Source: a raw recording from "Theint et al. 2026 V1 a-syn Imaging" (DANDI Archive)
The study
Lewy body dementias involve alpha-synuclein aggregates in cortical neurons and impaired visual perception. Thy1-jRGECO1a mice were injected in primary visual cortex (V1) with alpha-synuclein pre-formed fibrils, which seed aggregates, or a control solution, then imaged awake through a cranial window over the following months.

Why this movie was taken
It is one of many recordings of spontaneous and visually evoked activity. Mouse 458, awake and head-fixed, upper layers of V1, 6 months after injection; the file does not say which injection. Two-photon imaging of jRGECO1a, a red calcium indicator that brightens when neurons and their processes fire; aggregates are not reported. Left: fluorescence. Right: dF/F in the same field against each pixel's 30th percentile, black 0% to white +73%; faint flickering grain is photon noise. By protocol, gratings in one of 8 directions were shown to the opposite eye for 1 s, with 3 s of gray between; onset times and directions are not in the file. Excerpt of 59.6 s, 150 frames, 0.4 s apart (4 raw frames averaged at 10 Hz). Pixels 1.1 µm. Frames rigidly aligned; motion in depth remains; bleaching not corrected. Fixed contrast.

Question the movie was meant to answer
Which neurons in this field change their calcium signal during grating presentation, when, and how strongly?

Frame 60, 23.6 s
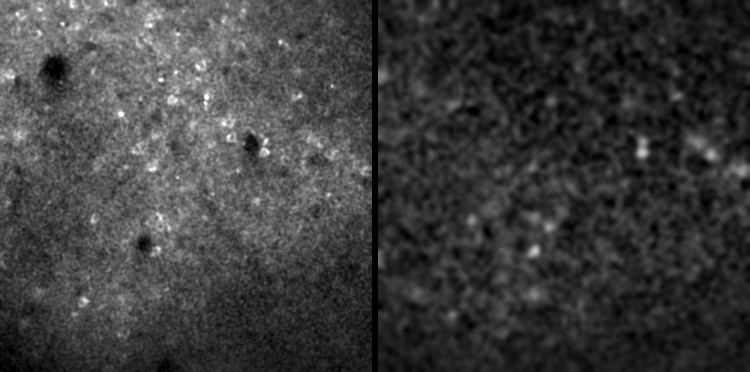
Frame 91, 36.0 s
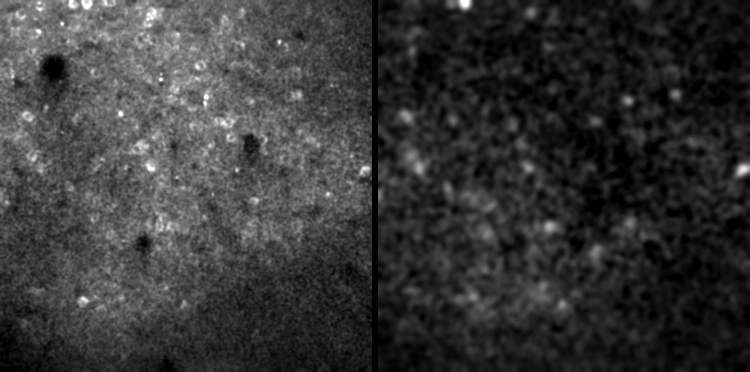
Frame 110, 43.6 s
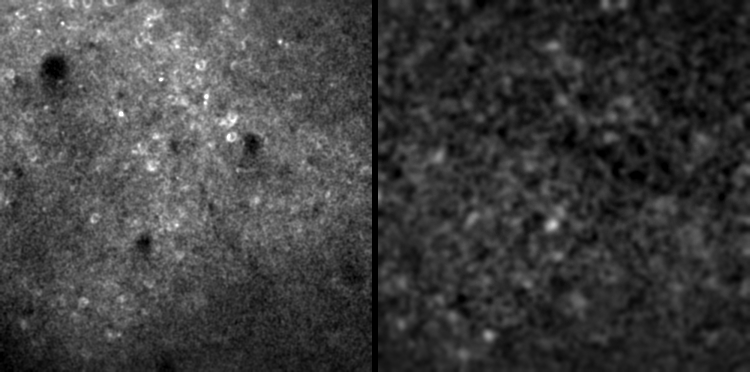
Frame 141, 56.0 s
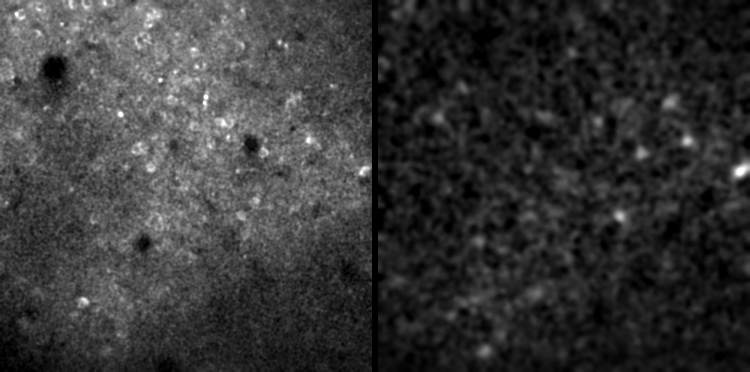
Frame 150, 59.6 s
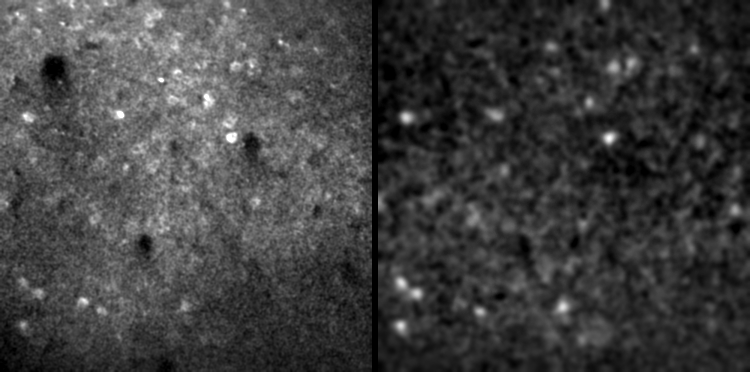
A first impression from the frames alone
The same lower-left cells brighten after both episodes of image disturbance, near 45.6 and 59.6 s. Seen: at 45.6 s two spots at the lower-left edge and one in the lower field brighten weakly to moderately. At 59.6 s spots in matching positions are much stronger, joined by another edge neighbour, and the lower pair cell is bright in both frames. Both frames follow disturbances recorded in the notes: slight structural change at 45.2 s, and sideways shifts of the lower field at 58.8 to 59.2 s. One edge cell is also faintly up at 34.0 s, so it is not exclusive to these events. Inference: these cells may belong to a movement- or arousal-coupled subset, as locomotion and arousal modulate a fraction of V1 neurons. Alternatively, the same brain displacement brings the same somata into the plane each time. The bright lower pair cell, whose soma is in plane throughout, suggests real firing contributes to at least part of the event.

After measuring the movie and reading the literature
Lower-left cells flash twice; one flash grating-timed
In an awake mouse's visual cortex a few of the same cells lit up twice about 14 seconds apart, but elsewhere most of them lit up only around expected grating times and stayed mostly quiet early in the strongest image disturbance, so a movement-linked group is not shown.

Cause cannot be decided: the file has no stimulus log, behavioural record or z-stack. What can be counted is below.

The flashes are real. Four of five lower-field cells brighten at about 45 s and again at 59 s in matching positions; the fifth joins only late. Three peak at 45.2 s, inside the disturbed frame rather than after it. The lower cell of the mid-field pair fires repeatedly and is no anchor.

The reader lacked grating timing. The field mean rises every 4 s, as the protocol predicts; this holds in three of four grating movies and neither spontaneous movie. The late flash is on that rhythm, the early one mid-gap. Away from both events, the nine peaks above z 3 in four of the cells all lie within a frame of a grating peak (32% expected), though they come from only six presentations. These cells therefore look grating-timed. The fifth, an edge cell, does not: it tracks image disturbance (r=0.65) and may largely reflect displacement.

A shared movement drive fits poorly. At 57.2-58 s, in the long disturbance, 27 cells are active, none shared with the final flash and a chance number with the 45 s event; one edge cell and one lower-field cell stay at baseline. Displacement alone also fits poorly for most cells: at 45.2 s there is no in-plane shift and static puncta keep their brightness, and decay resembles 73 isolated transients.

Several results go against my reading. At 59.2 s all five cells give their largest of 15 grating responses, in the most disturbed frame, so raised gain or displacement probably adds to it. Background texture at 45.2 s weakly resembles the final frames, lower-left puncta brighten during the late disturbance, and mean phase-folding favours the grating window clearly in only one cell.

Recurrence is weak: four of 138 cells are shared, 1.7 expected (p=0.075), and shuffled traces reach four in 51 of 200 runs. Other movies show no consistent shared pattern in disturbed frames. Averaging and residual depth motion could contribute, and the clip ends before the second flash decays.

I put about 50% on grating-timed cells that also joined a brief off-phase burst, with state or displacement enlarging the last response; the movement origin is inferred. The nearest paper opened, on fidgets, already shows field-wide bursts with little image movement; locomotion modulation and axial artefacts are also published. The source paper was not available. Nothing new is demonstrated.

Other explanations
1. Movement/arousal-coupled set firing in, or with raised gain after, both disturbances (about 20%). For: 114 is off-phase, with 14 active ROIs, the largest such burst outside 144-146; all 5 cells respond most to the one grating that follows a long disturbance. Against: E1 is up in 2 and LF2 in 2 of 7 disturbed frames; 27 ROIs are active at 144-146, 0 shared with 149/150 and 3 of 15 with 114/115 (2.9 expected); lag about 0 s at 114, about 2 s at 149. Untested: behaviour.
2. Axial displacement brings these somata into plane both times (about 25% as the main cause; likely a contributor for E2). For: E2 r=0.65; background texture of 114 resembles 149 and 150 best (0.049, 0.042; SD 0.018); puncta pattern 114 vs 149 0.27 (SD 0.12); 8 lower-left puncta brighten at 145-147 and 149-150 (z about 3-4), suggesting local plane change there. Against: no in-plane shift or puncta dimming at 114; E1, LF and LF2 have r=0.05, 0.29, -0.19 with disturbance outside the events and 9 of 9 grating-phase peaks; transient-like decay. Texture may carry neuropil activity: on-phase 110, 60, 30, 90 also resemble one another. Untested: z-stack.
3. Unrelated transients paired after the fact (about 5%). For: 51 of 200 shuffles reach 4 shared ROIs; without the named cells similarity is 0.221 (114-149, 97th percentile) and 0.016 (115-150). Against: the paired flashes are large and share cells close together.
4. Display or encoding artefact (<1%): checks.

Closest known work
Nearest: PMC9512619 (passages read): in passively viewing mice, startle-like fidgets give field-wide events with little image movement, in up to 47% of excitatory neurons. Same: a brief off-stimulus burst without measurable shift. Differs: behaviour was filmed there and is unknown here. Left as new: nothing demonstrated.
PMC5030095 (passages read): 47% of V1 excitatory neurons locomotion-responsive during visual stimulation, 28% in darkness. Here there is no running record.
PMC7318612 (passages read): axial shifts of several microns create false signals, especially in boutons, and alter the correlation with running; somata are less affected. Here somata, no reference volume.
PMC8376248 (passages read): ensembles recur within spontaneous and evoked V1 activity. Here the recurrence of four ROIs is within shuffles.

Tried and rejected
Block shifts do not measure depth: 0 px at 114, though 1-2 px are found at 148-149. Texture similarity with active cells masked finds the long disturbance (adjacent 0.10-0.16 in most of 144-150) but mixes neuropil activity with depth. Lower-left puncta: only 8, noisy (114 vs 149 0.77, far SD 0.39). Population similarity 114-149 of 0.35: 26% of frames have a best match as good.
Processing: averaging 4 raw frames hides motion within 0.4 s and could blend a brief plane change with firing; rigid alignment leaves depth motion and local warping; one brightness baseline per pixel cannot remove a plane change; the excerpt ends at frame 150, so decay of the second flash cannot be tested. Averaging or contrast alone would not make cell-sized spots, which are in the fluorescence panel too.

